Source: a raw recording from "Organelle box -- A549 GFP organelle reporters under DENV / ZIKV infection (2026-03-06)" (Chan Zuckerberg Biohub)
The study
Live A549 human lung adenocarcinoma cells, each well carrying one GFP-tagged organelle marker, were imaged in 3D every 6 hours on a spinning-disk confocal in two uninfected replicate wells, a Dengue-virus well and a Zika-virus well.

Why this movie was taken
It is one of 9 Dengue fields from well C1 for the MAP4 marker, to be compared with 18 uninfected and 8 Zika fields; it was not chosen for what it shows. Left panel: GFP-tagged MAP4, marking microtubules, as a maximum projection that may not span the cells' whole depth, reduced in size, gamma 0.7; the brightest parts can saturate. Right panel: label-free phase of the same field, one plane, reconstructed from brightfield. Scale 0.353 µm per pixel. There are 4 frames, at 0, 6, 12 and 18 h after the first; filming began a few hours after virus was added, at an unstated dose. No channel reports which cells are infected. Cells can move, divide or detach unseen between frames, and bleaching, drift and focus are uncorrected. Fields of one well may overlap and are not independent replicates.

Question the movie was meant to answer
Do the microtubule marker, cell shape and cell cover change over 18 h in a Dengue-exposed well, and does any change differ from uninfected wells?

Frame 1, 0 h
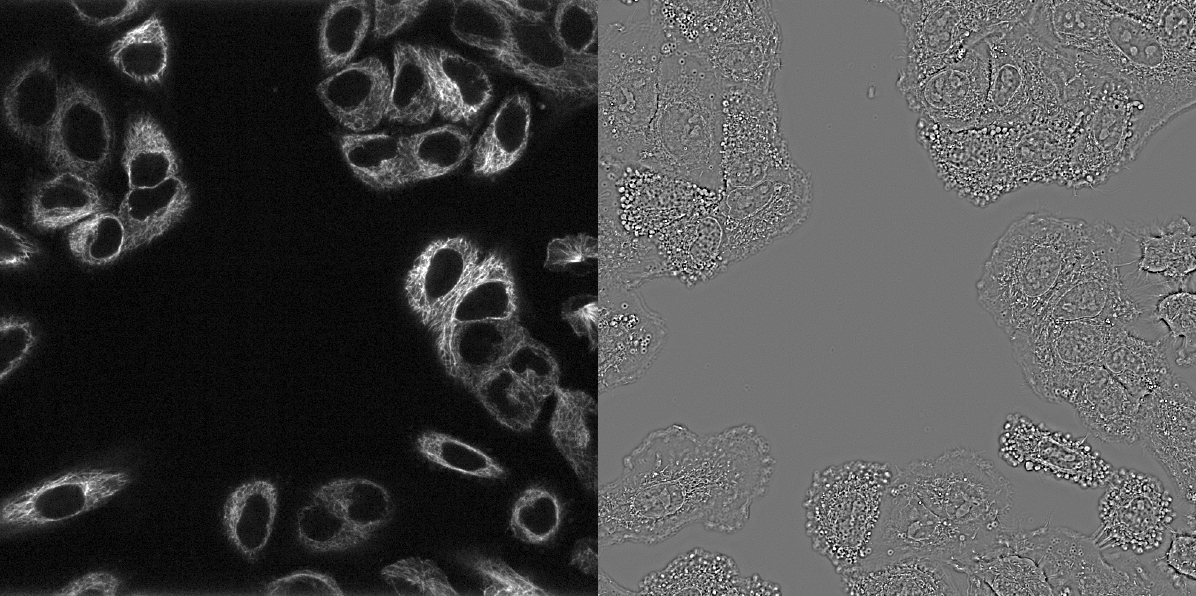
These A549 cells, a lung epithelial line, carry GFP-tagged MAP4, which binds along microtubules and helps stabilise them. In interphase, microtubules mostly grow outward from the centrosome and Golgi, positioning organelles and providing tracks for dynein and kinesin. Dengue virus enters by endocytosis, replicates on remodelled ER membranes, usually near the nucleus, and exits through the secretory pathway, so infection could plausibly alter this network. In U2OS cells, a Dengue protease reporter responded from about 8 h and reached half its maximum near 14 h (PMC9640912), so this 18 h window could include active replication, though nothing here shows which cells are infected.

At this first time point, a few hours after exposure, the network looks intact. MAP4 labels fine interlaced filaments around nuclei that exclude it, while thin spread margins seen in phase carry little signal. Several nuclei are indented, some beside dense filaments, possibly where the centrosome and Golgi sit. Two neighbouring compact cells at one edge of the field have filaments fanning from a bright focus and retraction fibres around them, so they are probably new daughters respreading, although contraction could look similar. Signal differs between neighbours, probably through reporter expression and cell thickness. The cells form cohesive islands over about 55% of the field. Phase shows some cells packed with granules or droplets, others smooth. Uninfected fields show the same mixture at this time, so it does not by itself indicate infection.

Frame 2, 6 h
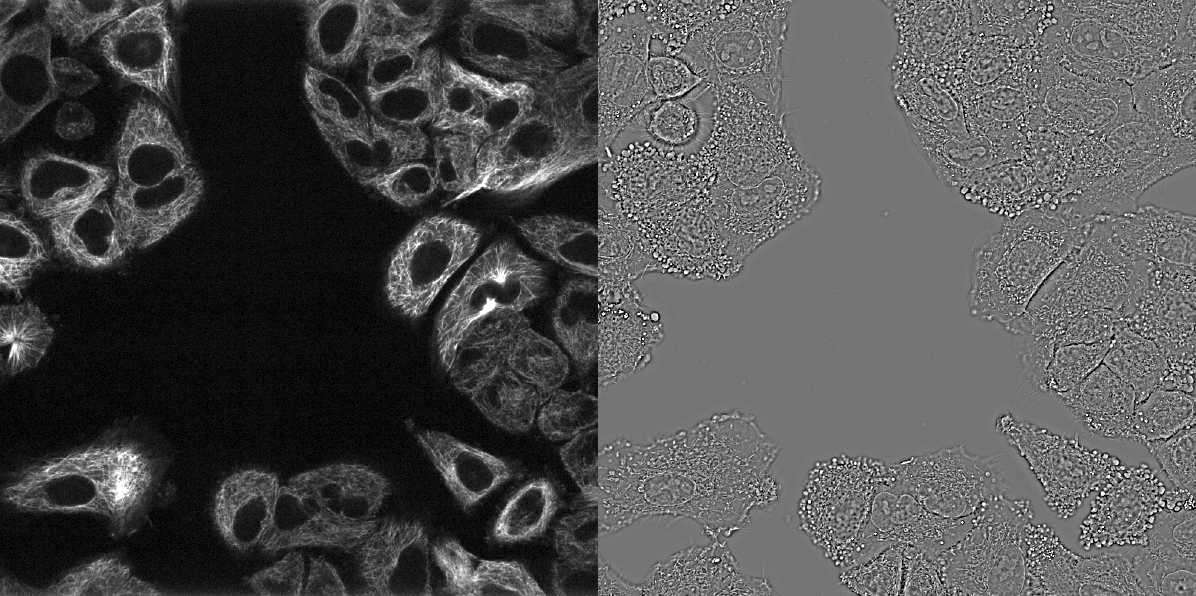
The A549 cells are still spreading and dividing, with no sign of a collapsing microtubule network. In the right-hand island, one cell has two bright MAP4 asters about 10 µm apart on opposite sides of a nucleus that each of them indents. The nucleus still excludes MAP4, so this is probably prophase: the duplicated centrosomes have separated and are nucleating more microtubules before the envelope breaks down. In the upper left island, two small, rounded neighbours with weak MAP4 now sit where one weakly labelled interphase cell lay at 0 h. Retraction fibres surround them, making new daughters likelier than dying cells.

Elsewhere cell cover has grown from about 55% to 62%. The upper and lower right islands already touch at their front corner, with a gap left behind it, and the compact pair at the right edge appears to have given way to flatter cells, as respreading daughters would. MAP4 bundles run along one free margin and into a tapered process, consistent with microtubules aligning with the cell's elongation. The lower left cell has gained a dense mass of MAP4 between its nucleus and a lamella already present at 0 h. MAP4 signal now extends over more of each cell, but focused uninfected fields show a similar rise, so shared spreading or focal depth is likelier than a viral effect. Granular cells persist without obviously spreading to their neighbours.

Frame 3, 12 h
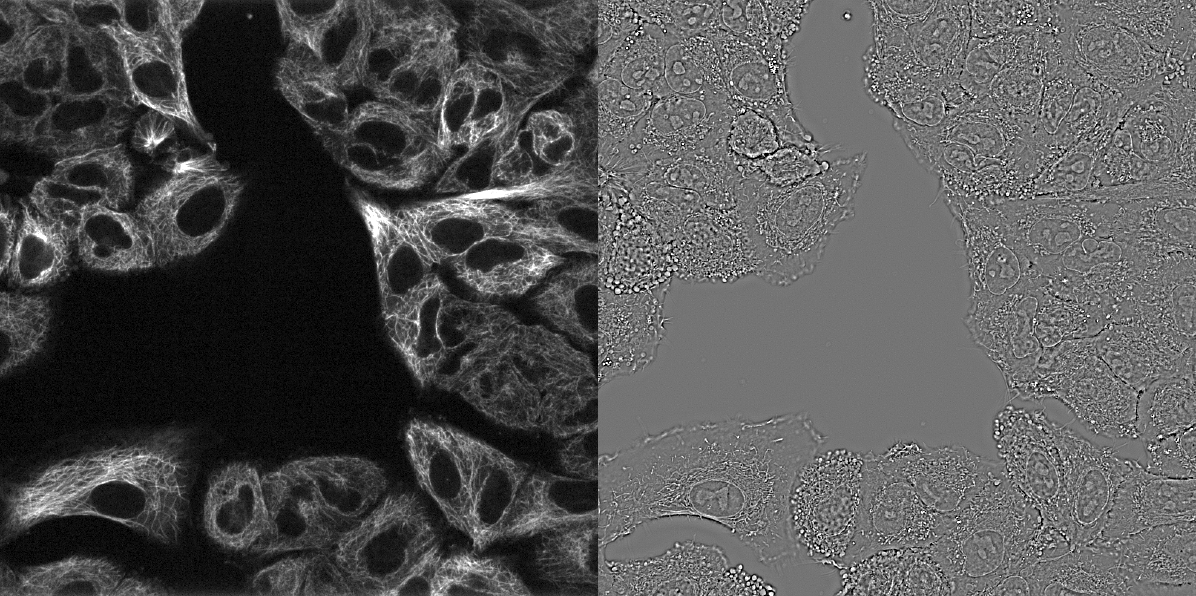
The A549 islands are still growing, raising cover to about 71% of the field, and the upper and lower right islands have closed the gap left behind their first contact at 6 h. The dense MAP4 bundle that edged the upper one then appears to lie along the seam. Where the two-aster cell sat there are now several interphase cells with fine networks around intact nuclei. This supports the prophase reading and suggests division finished unseen, although migration mixes the neighbours. The two rounded cells in the upper left have given way to flat, weakly labelled ones, favouring respread daughters over dying cells.

Nearby, two compact, sharply outlined cells lie against each other, with MAP4 fanning from a bright focus in each. They are probably another newly divided pair, since similar pairs occur in uninfected fields, although contraction is possible. The lower left cell has replaced its dense MAP4 focus with long filaments fanning into its lamella. Phase shows that lamella was already broad at 0 h, so microtubules have extended further into an existing protrusion, which has also enlarged to abut its granular neighbour. Granular cells persist, but granularity has not visibly spread. No network collapse or cell loss is evident, which rules out neither early infection nor a subtle effect.

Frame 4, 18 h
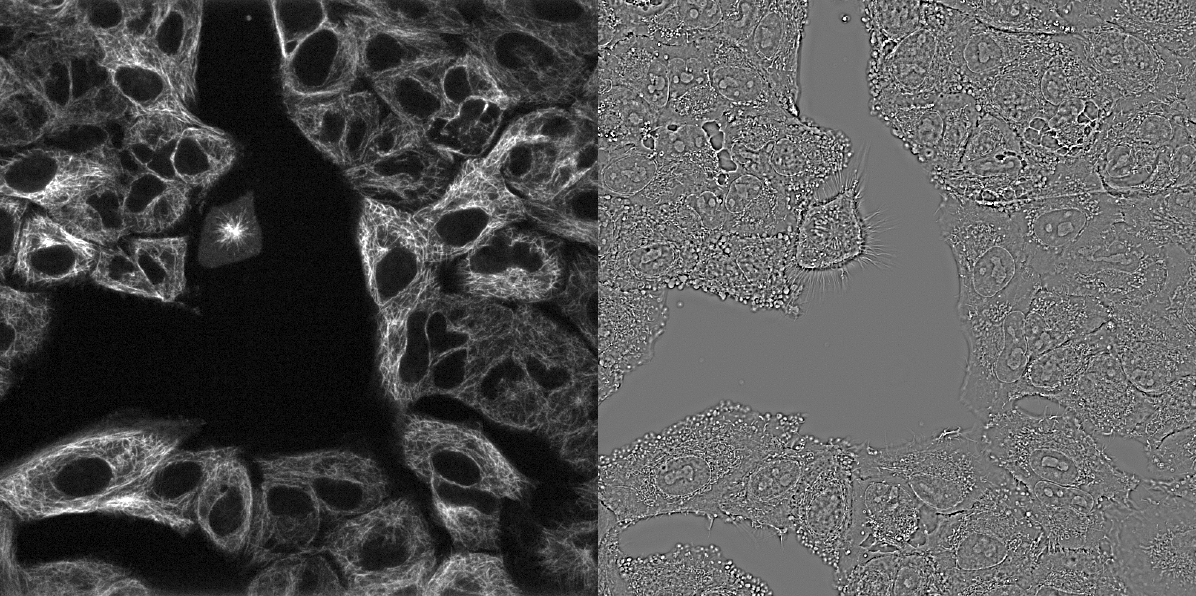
A cell at the free edge of the upper left island has entered mitosis, showing that cells in this exposed well still cycle late in filming. It is probably the large interphase cell that stood there at 12 h, now compact and ringed by retraction fibres marking its former spread area. MAP4 no longer outlines a nucleus: it marks a single aster of short microtubules over a diffuse haze, fitting envelope breakdown and release of MAP4 as the interphase network disassembles. The single focus suggests prometaphase with unseparated poles, an end-on spindle, or a monopolar defect. A cell with one aster over the same haze occurs in an uninfected field at 18 h, so this appearance is not specific to Dengue.

Where the two compact cells lay at 12 h, there are now flat interphase cells, favouring respread daughters. The seam bundle has dispersed. A second well-labelled cell now lies between the lower left cell and its granular neighbour; it could be a daughter or a migrant. Vacuole-like bodies are now evident in both upper islands and beside the granular cell below. In the right one, a cell has large MAP4-free spaces around its nucleus, crossed only by thin strands. Stress, endocytic swelling or infection could explain them, and some may be gaps between cells. Nothing comparable was obvious in four uninfected fields, while another Dengue field had a few, too small a sample to assign a cause. Elsewhere filaments remain intact and cover has risen to about 75%.

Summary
MAP4 binds and stabilises microtubules, which support A549 cell shape and organelle transport and are rebuilt at each division. At 0 h, intact filament networks surrounded MAP4-free nuclei in separate, cohesive islands, and one compact pair with retraction fibres had probably just divided. By 6 h the islands were expanding and the right-hand ones touched at one corner. One cell carried two asters indenting its nucleus, probably in prophase, and two rounded cells had replaced a single interphase cell. By 12 h, cells with interphase networks occupied both sites, the right-hand islands had closed along a thick MAP4 bundle, another compact pair had appeared, and the lower left cell's filaments fanned into a lamella already present at 0 h. By 18 h the bundle had dispersed, a second cell lay beside the lower left one, and the central gap had narrowed, though free substrate remained. One compact edge cell now had a single aster, diffuse MAP4 and retraction fibres, consistent with early mitosis. Vacuole-like bodies were evident, chiefly in both upper islands. Divisions are inferred from paired cells and before-and-after positions, because no cleavage was caught.

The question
Partly. Cell cover rose at every step, from about 55% to 75% of the field, through spreading and probably division and migration. Cells became more joined, and MAP4 signal extended over more of the cell area, from about 61% to 82% in the first 6 h and 88 to 90% later. Microtubules reorganised locally, with asters at 6 and 18 h and the seam bundle at 12 h, but no field-wide collapse or lasting rearrangement appears. Compared with four uninfected fields, the change is similar: their cover rose by 16 to 24 percentage points against 20 here, and the three that stayed in focus also gained MAP4-labelled area, mostly in the first 6 h. They also contain granular cells, indented nuclei, compact pairs and a single-aster cell. I therefore see no clear Dengue-specific change in the network, shape or cover; the vacuole-like bodies are the only candidate. This compares a few fields from few wells, with no infection marker or known dose, and I would not read MAP4 brightness as abundance, given saturation, bleaching, focus and cell thickness. A subtle or later effect remains possible.

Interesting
First, vacuole-like bodies appear at 18 h, and one right-hand cell has MAP4-free spaces around its nucleus. Nothing comparable was obvious in four uninfected fields, while a second field from this Dengue well had a few. Infection, stress or gaps between cells could explain them, and confidence in a viral cause is low. Counting them blind across all fields, with infection, membrane and lysosome labels, would test it. The single aster at 18 h needs no viral explanation, because an uninfected cell shows the same.

Second, granularity may be reversible. The very granular lower right cells at 0 h seem to give way to smoother, spread cells by 12 to 18 h, while other granular cells persist. A lone granular cell in an uninfected field also looks smoother as it spreads, so recovery from plating or handling stress is plausible. Confidence is low to moderate, because cells may have swapped places. Lineage tracking with lipid and lysosome dyes would test it.

Third, many nuclear shadows are lobed or crossed by MAP4 strands, clearly in the right island at 18 h. This could reflect centrosomal indentation, multinucleation or overlapping cells. The shapes are clear, the cause is not. Since indented nuclei were present at 0 h and also occur in uninfected fields, infection is not needed to explain them. DNA, lamin and membrane labels in 3D would distinguish these.

